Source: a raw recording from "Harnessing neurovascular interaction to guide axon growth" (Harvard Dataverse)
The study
The authors grow microvessels from human brain endothelial cells (hCMEC/D3, unlabelled) and GFP-labelled human brain pericytes in a collagen/hyaluronan hydrogel inside a microfluidic device. This assay tests their barrier function; no neurons are described in it.

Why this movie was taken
It is one of several stage positions recorded during perfusion of 4-kDa FITC-dextran through the gel, outside the vessels. The collection includes recordings with and without thrombin, used as a negative control for the barrier. The file name indicates static culture (read as grown without flow) and names no thrombin; day 5 is inferred from the paper. Grey is 488 nm fluorescence: GFP (bright cells) and dextran (diffuse) share one channel, and regions lacking both look dark. Single confocal plane, 0.82 µm/pixel, 72 frames at 60 s steps: frames 1-60 cover 0-59.0 min and frames 61-72 cover 65.4-76.4 min, after a pause. Time 0 is the first frame; perfusion onset and pump rate are unrecorded. Images are smoothed, shrunk and shown at one fixed contrast (gamma 0.7), and are not registered, so gel or focus drift can move cells or take them out of plane. The field need not contain a lumen.

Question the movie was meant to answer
How is dextran distributed in the gel and relative to any vessel lumens over time, and does it enter them?

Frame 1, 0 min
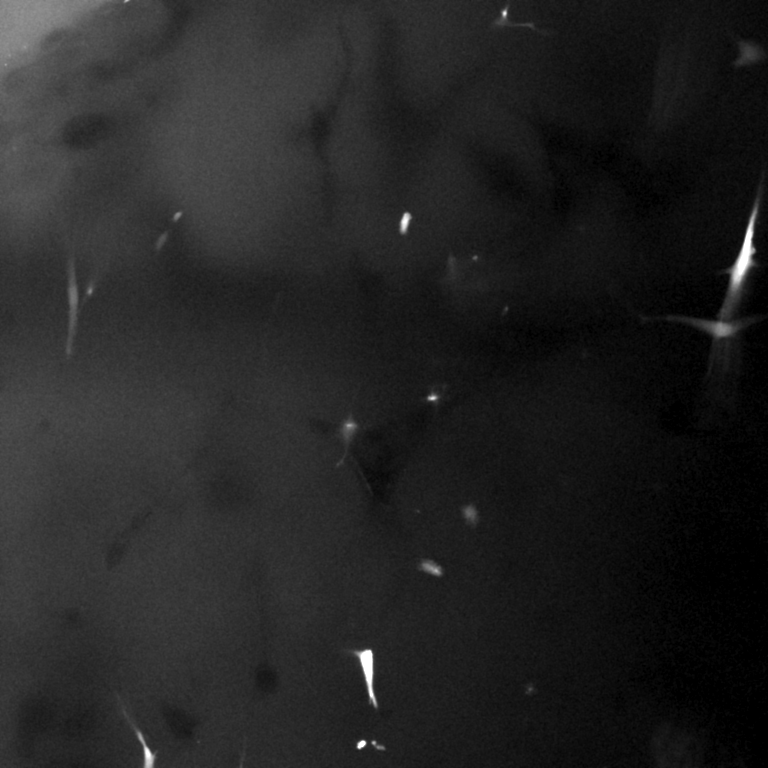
Human brain endothelial cells and pericytes share a collagen/hyaluronan gel here as a pared-down blood-brain barrier. In brain capillaries, tight junctions seal endothelial cells into a tube and pericytes wrap the outside, supporting that seal. The experiment tests the barrier from the tissue side: 4-kDa FITC-dextran, small enough to move readily through a hydrated gel, is supplied outside the vessels, so a sealed lumen should stay dark while the gel around it fills. At this size, diffusion over about a millimetre should take roughly an hour, longer if the matrix hinders it.

Dextran has probably already begun to enter, since the diffuse signal is strongest at the upper-left corner and fades to near black along the right edge, though uneven background could contribute. The GFP-pericytes are sparse: some are spindles with long, thin processes, spread in the matrix, while small, compact bright bodies may be rounded cells, fragments or processes cut in cross-section. Dark ovals and streaks within the brighter gel mark places that lack dextran, probably unlabelled endothelial cells or cords, possibly lumens. One plane cannot separate these, and no clearly walled tube is visible. The broad dim band across the gel is too diffuse to call a vessel.

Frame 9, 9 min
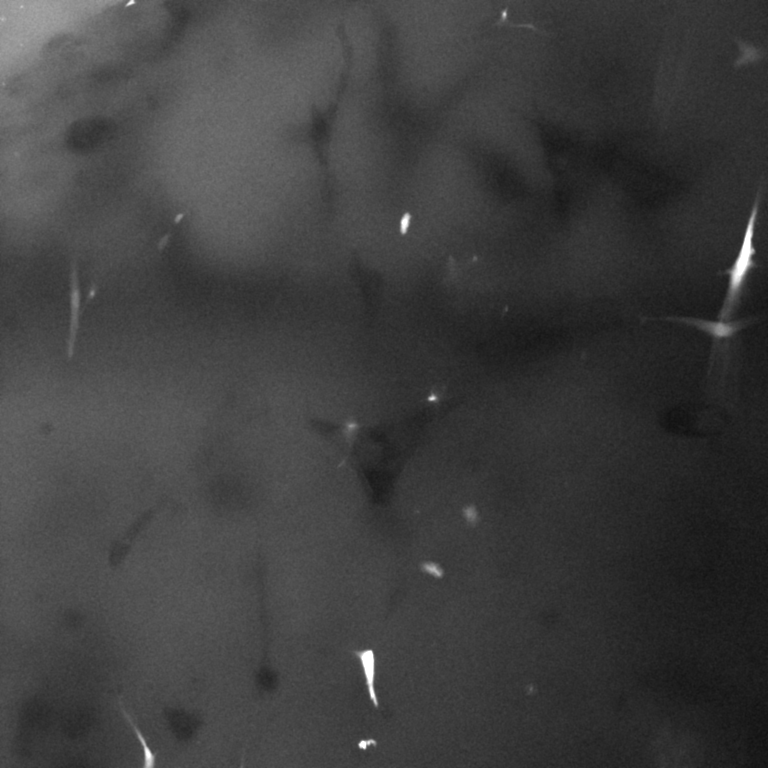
Dextran is spreading through the gel. The diffuse signal climbs steadily over these eight minutes, roughly doubling on average, and even the right side, nearly black at the start, is now grey. Because the rise runs across the whole field while the pericytes hold their shapes, it points to tracer arriving and makes fixed uneven background an unlikely sole cause. The upper-left corner remains brightest, consistent with supply from that side. Diffusion probably carries much of it, but perfusion-driven flow through the gel could help.

The gel near that corner also moves. The left spindle-shaped pericyte and the dark cells above it shift together by about 2-4 µm away from the corner, while cells at the centre move less than 1 µm. A shared shift that fades with distance suggests the gel is being pushed or is swelling, perhaps as perfusion pressure builds, rather than cells migrating.

The filling gel now outlines what excludes the tracer. A three-armed body at the centre, a thin process ending in a rounded body below it, and branched shapes above stand out as dark silhouettes, probably unlabelled endothelial cells or short cords. Intact membranes alone would keep dextran out, so darkness does not yet demonstrate a sealed lumen. The oval near the right-hand pericytes has a dark rim and a paler part inside, which could be a cut cord or lumen, a vacuolated cell, or out-of-plane dextran.

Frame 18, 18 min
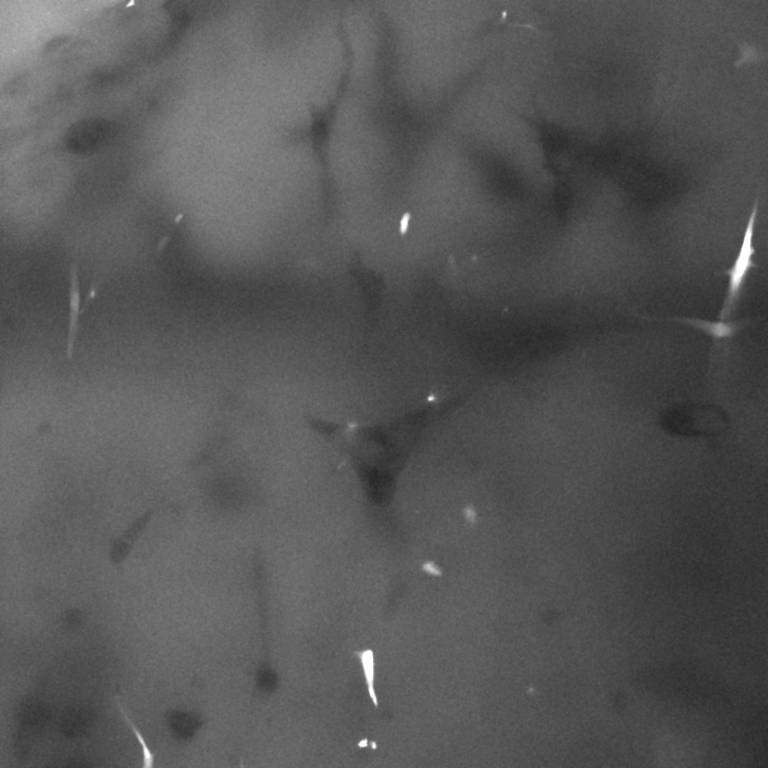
Dextran is still loading the gel, and the gradient across it is flattening. The diffuse signal rises gradually, with no sharp front, and the right side gains proportionally more as it catches up with the left. This fits a small tracer spreading down its gradient through a hydrated matrix, though slow flow through the gel could add to it.

The unlabelled cells exclude dextran, so their silhouettes sharpen as the gel around them fills. The three-armed body, the process with its rounded end and the branched shapes above keep their form and place, so the change is in the tracer, not in the cells. The oval below the right-hand pericytes now shows a clear dark rim around a paler interior, which has brightened along with the gel. If this is a cut lumen, dextran may already be inside; light from above or below the plane could give the same look. The broad band brightens but stays dimmer than the gel on either side, perhaps because a tracer-poor structure lies out of focus.

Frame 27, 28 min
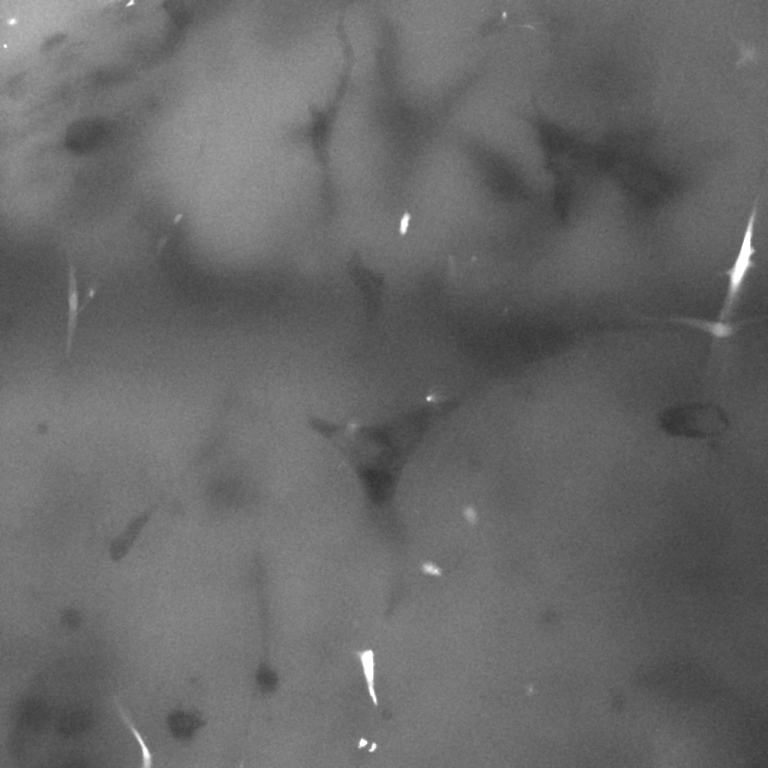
Dextran is still accumulating in the gel: the diffuse signal rises smoothly, without a front or jump, including on the slower right side. Supply therefore still exceeds loss here, and the gel has not reached a plateau.

The unlabelled cells stay dark against this brighter gel, which argues for real exclusion rather than late filling. Free 4-kDa dextran would probably cross a cell-sized gap within seconds, so the three-armed body should have filled by now if it were open to the gel. Intact membranes would be enough to explain this, with or without a sealed lumen. By the same reasoning, the broad band is unlikely to be open gel lagging behind; an out-of-focus excluding structure or uneven light collection fits better. The oval's interior still rises with the gel, leaving its status unresolved.

The fainter pericytes stand out less, probably because dextran raises the background around their GFP; their shapes persist, with no clear sign of retraction.

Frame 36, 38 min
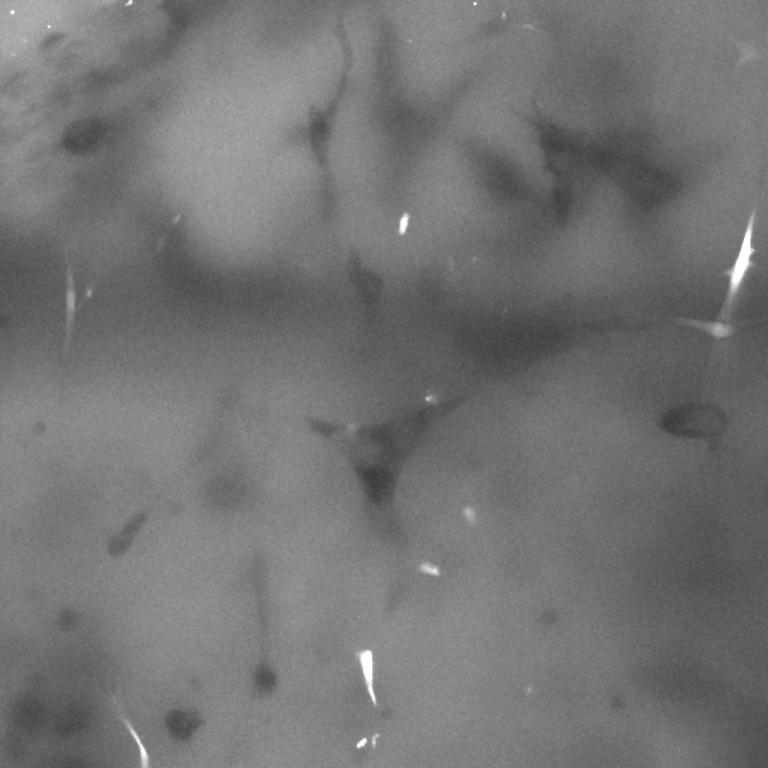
Dextran keeps loading the gel, again smoothly and without a front. The diffuse signal gains about 15% on average, more on the slower right side, so this part of the gel has still not equilibrated with its supply. The band brightens too, but keeps the same fraction of its surroundings' brightness, as expected if something dims it optically rather than delays its filling.

The unlabelled cells remain dark overall, with no sudden filling that would suggest a breached membrane or lumen. The three-armed body greys only in proportion to the gel, most simply from tracer glowing above and below the plane. The oval's interior also brightens in step with the gel but stays below it, at about 75% on average and 85% at its palest. A constant fraction fits out-of-plane light, or a space already open to the gel and partly hidden by the cell; it is not gradual leakage.

The pericyte and dark cells near the left edge shift together by about 1-2 µm back toward that edge, while those at the centre and right move less than 1 µm. The early outward push near the supply corner is therefore partly reversing, which fits slight gel recoil rather than cells migrating.

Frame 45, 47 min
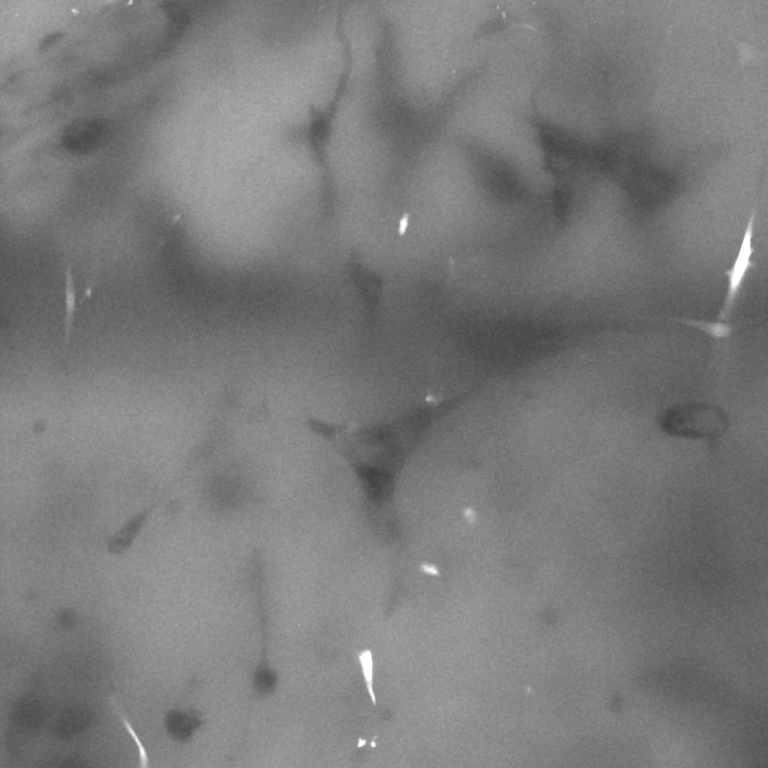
Dextran loading is slowing but continues across most of this field. The gel gains about 9% over these nine minutes, least in the pale gel above the band (about 6%) and most toward the right, where it exceeds 15%. The right side is thus still catching up. The upper-left corner no longer stands out, and it dims outright by about 7% while the rest rises. Either supply there has weakened or a small focus or gel shift has brought different material into the plane; the fine outlines of several cells change too.

The oval's dark rim is now crisper, but its interior still sits at roughly three-quarters of the nearby gel's brightness, and below it even at its palest. It therefore shows no new dextran entry. The three-armed body keeps its darkest core at little over 40% of gel brightness, and the small club-shaped cell at lower left stays at about three-quarters, so paler patches inside them do not amount to net uptake. Neither fills abruptly, so there is no clear sign of a breach.

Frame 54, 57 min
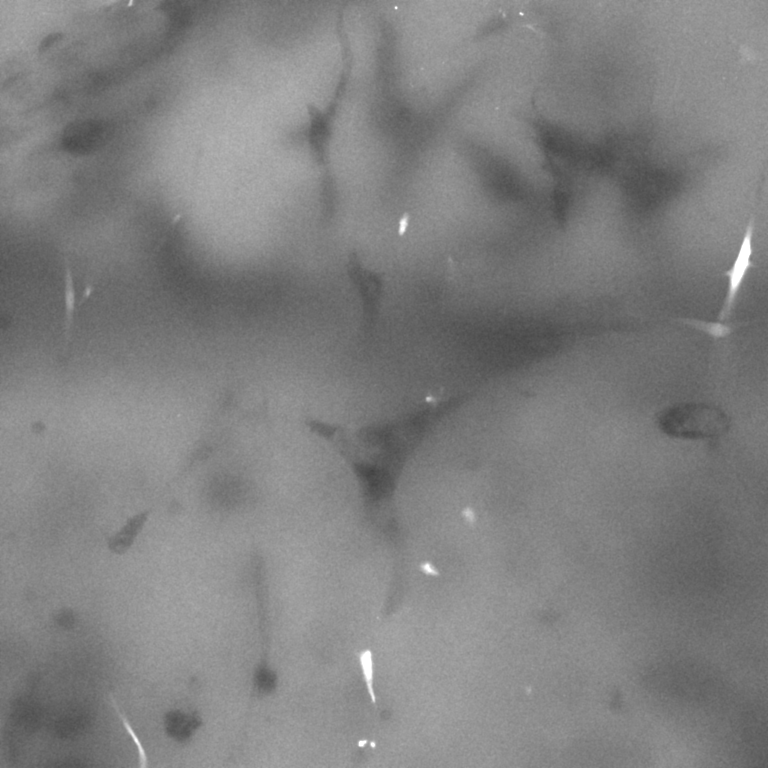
Dextran is still accumulating in this field, more slowly than before: the gel gains about 6% over these nine minutes and closer to 10% on the slower right side. Supply therefore still exceeds loss, although the approach toward balance is clear. The broad band brightens in proportion and keeps the same fraction of its flanks' brightness as it has since early loading. That fits excluding material out of focus or uneven light collection better than a gel still filling, whereas the right side does show continued filling.

The unlabelled cells still exclude the tracer, and none fills suddenly. The cell within the band and the thin process below the three-armed body look sharper, and the oval's interior looks more mottled, so a small focus shift is likely. The oval's interior remains at about three-quarters of gel brightness, and the club-shaped cell is likewise unchanged relative to the gel, which argues against progressive uptake in either. The core of the three-armed body is very slightly paler relative to the gel, which the same focus shift could explain. Pericytes keep their shapes.

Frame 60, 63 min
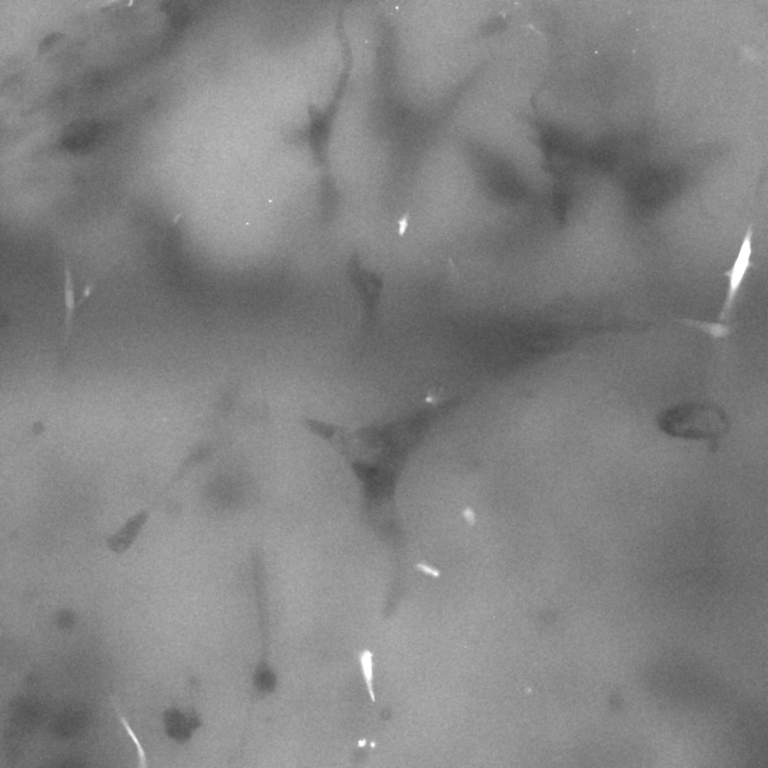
Dextran entry is slow now but has not stopped: over these six minutes the gel gains about 2.5%, or roughly 0.4% per minute, and the lower-right gel gains 4-5%. The far side is still catching up while the gel nearest the supply is almost level. Slowing toward balance explains this most simply, although an unseen perfusion change or bleaching could contribute.

The unlabelled cells remain dark, with no sudden filling. The club-shaped cell now shows more of a thin process running toward a dark body left of the three-armed body, and the compact GFP body below the three-armed body looks rod-like. Because several fine structures sharpen together, slow focal drift is more likely than outgrowth or pericyte remodelling.

Tiny bright points are becoming common in the pale gel above the band and near the upper-right edge. Some can be followed from minute to minute, moving several micrometres while neighbouring cells stay still, so they are mobile particles. They may be debris or dextran aggregates carried by flow through the gel, but their identity is unknown.

The oval keeps an uneven dark rim and an interior dimmer than the gel, which still does not show an open lumen or dextran entry.

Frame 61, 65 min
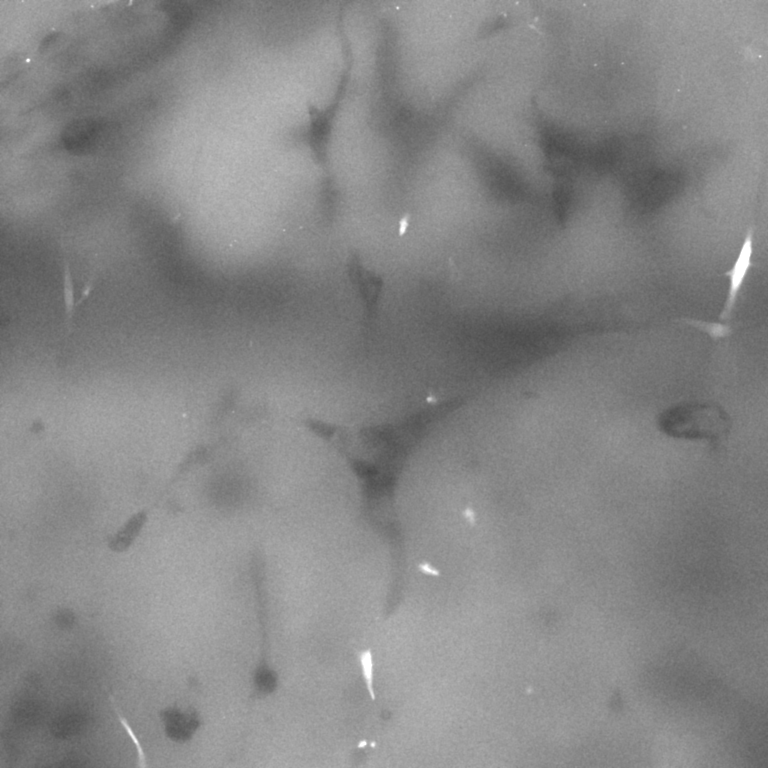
Dextran in the gel rises by about 4% across the recording pause, which separates these two frames by some six minutes. The gain reaches 6-8% in the lower-right gel and almost nothing near the upper-left supply corner, so the slower side is still catching up. The average step is somewhat larger than the preceding trend predicts. Continued entry probably explains most of it; a small refocus, a change in perfusion or a rest from bleaching could add the remainder.

The unlabelled cells still exclude the tracer, and none fills. The oval keeps a dark rim around an uneven interior at about three-quarters of gel brightness, so it still does not reveal whether dextran is inside.

The cells look slightly different because the pause has probably left another slice of them in view. The lower arm of the three-armed body is darker and more continuous, a small dark body at lower right gains a pointed outline, and the rod-like GFP body becomes wedge-shaped. Such small, scattered changes fit refocusing better than coordinated outgrowth.

The tiny bright points above the band lie in different places after the pause, as expected for mobile particles; they do not report dissolved dextran.

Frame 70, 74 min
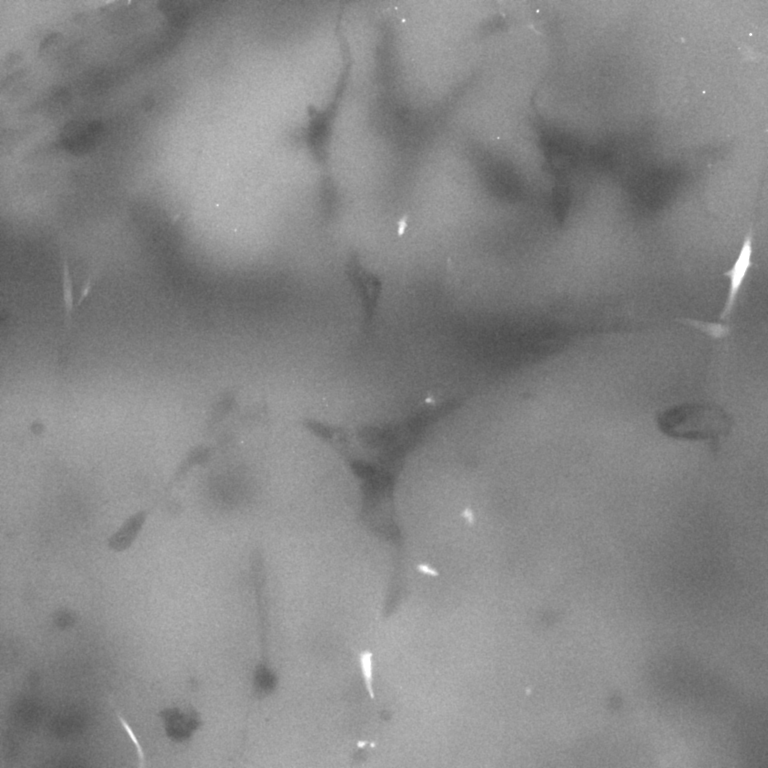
Dextran has now reached a near-plateau: over these nine minutes the gel gains less than 1%, about 0.1% per minute, while regional differences persist. Before the pause it was still rising about four times faster. Supply and loss look roughly balanced, but the slope drops more abruptly across the pause than gradual filling would predict, so altered perfusion or imaging conditions could contribute alongside equilibration and bleaching.

The unlabelled cells continue to exclude the tracer. The three-armed body's darkest core stays near half of gel brightness without filling further, which argues against fast leakage or uptake. The oval's rim is fainter on its right side, while its interior stays at about three-quarters of gel brightness; a changed focal slice explains this better than an opening wall. Without an identified lumen the movie shows exclusion by cells rather than a tested vessel barrier. Pericytes hold their shapes, showing no visible retraction.

The tiny bright points keep moving while neighbouring cells barely change, with a net drift toward the right of about 5 µm per minute. A shared direction, away from the supply side, suggests slow flow through the gel carrying debris or dextran aggregates.

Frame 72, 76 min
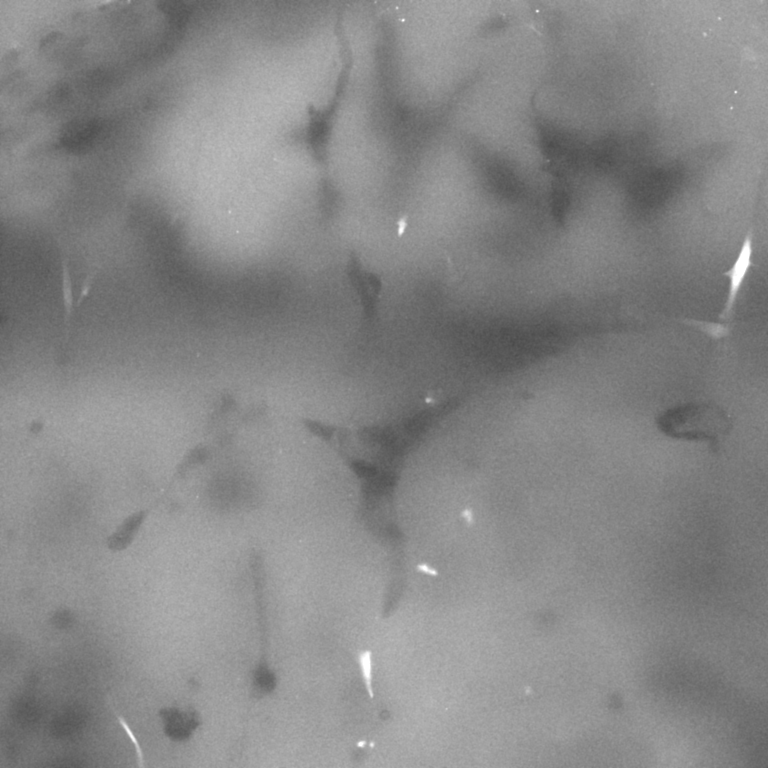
Dextran remains at its plateau: over these last two minutes the gel keeps essentially the same brightness and regional pattern, so no new loading or washout is apparent. The unlabelled cells still exclude it, and the three-armed body, the club-shaped cell and the pericytes hold their form.

The right side of the oval's rim is now barely distinguishable from its interior, and the cell within the band shows less of its pale centre. Such small changes fit a slight focus shift better than remodelling. Some tiny bright points stay in place near the upper edge while others change position, suggesting a mix of stuck and mobile particles.

Overall, dextran kept entering the gel throughout the first hour and levelled off only after the pause, while most unlabelled cells stayed darker than the gel. Intact membranes suffice to explain that exclusion; without an identified lumen, this field does not test the endothelial barrier.

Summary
Endothelial cells and pericytes share a hydrated gel here. Small dextran can move through its pores, whereas intact cell membranes, or in a true vessel a sealed endothelial wall, should hold it back. Dextran was probably already entering from the upper-left side at 0 min. It spread without a visible front and raised the gel signal throughout the first 59 min, with gains per nine minutes falling from over 50% to about 6%. The right side rose from near black to close to the left side's level. The signal gained another 4% across the recording pause and was nearly level from 65 to 76 min, suggesting that supply and loss roughly balanced. The slope fell abruptly across the pause, so a changed perfusion or imaging condition, or bleaching, could also have flattened the rise. Diffusion probably carried much of the tracer, perhaps helped by flow.

As the gel filled, unlabelled cells, probably endothelial, emerged as dark silhouettes and none filled abruptly. GFP-pericytes largely kept their shapes. Their fainter processes became harder to see as dextran raised the background, with no clear sign of retraction. Cells near the supply corner shifted together by 2-4 µm in the first eight minutes and then drifted partly back, which fits gel deformation; changing outlines elsewhere fit focus drift.

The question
The movie answers this partly. It shows dextran distribution in the gel clearly: a left-to-right gradient at 0 min, the right side at about 70% of the left by 26 min and about 95% by 65 min, and a near-plateau from 65 to 76 min with persistent regional differences. The broad band stays dimmer by a constant fraction from about 8 min on, so it is not lagging gel; out-of-focus excluding material or uneven light collection is more likely.

It does not show whether dextran enters lumens, because none can be identified. The three-armed body's core remains at about 40-50% of gel brightness, but intact membranes alone explain that. The oval's interior stays at about three-quarters of gel brightness from 8 to 76 min. This rules out visible progressive filling but cannot separate out-of-plane light from a space already open to the gel. There is no within-movie thrombin comparison.

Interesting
1. The three-armed body has concave sides, and one arm runs toward the broad band, whose edge continues toward a right-hand pericyte. These cells could form a tensioned cord extending out of plane. Confidence is low to moderate; a z-stack with CD31 and actin staining, then myosin inhibition or laser cutting to look for recoil, would test it.

2. A GFP body beside the three-armed body's left arm, with thin processes along its edge, is distinct at 0 min but faint by 26 min and barely visible by 44 min. It could be a pericyte contacting an endothelial cell. Its signal above the local background is about the same at the end as at the start, so it is mainly masked by dextran rather than bleached or withdrawn. Confidence in contact is low; a red pericyte label, an endothelial marker and z-stacks would test it.

3. Tiny bright points become more numerous late, especially toward the upper right, and move several micrometres per minute while cells barely move. In the last 12 frames they drift on average about 5 µm per minute to the right, away from the supply side, with no clear net drift in the first 20 min. They could be debris, dextran aggregates or vesicles carried by flow. Confidence that some are mobile is high and that flow carries them moderate, but their identity is unknown. Faster tracking with the pump on and off, filtered dextran and cell-free gels would help.

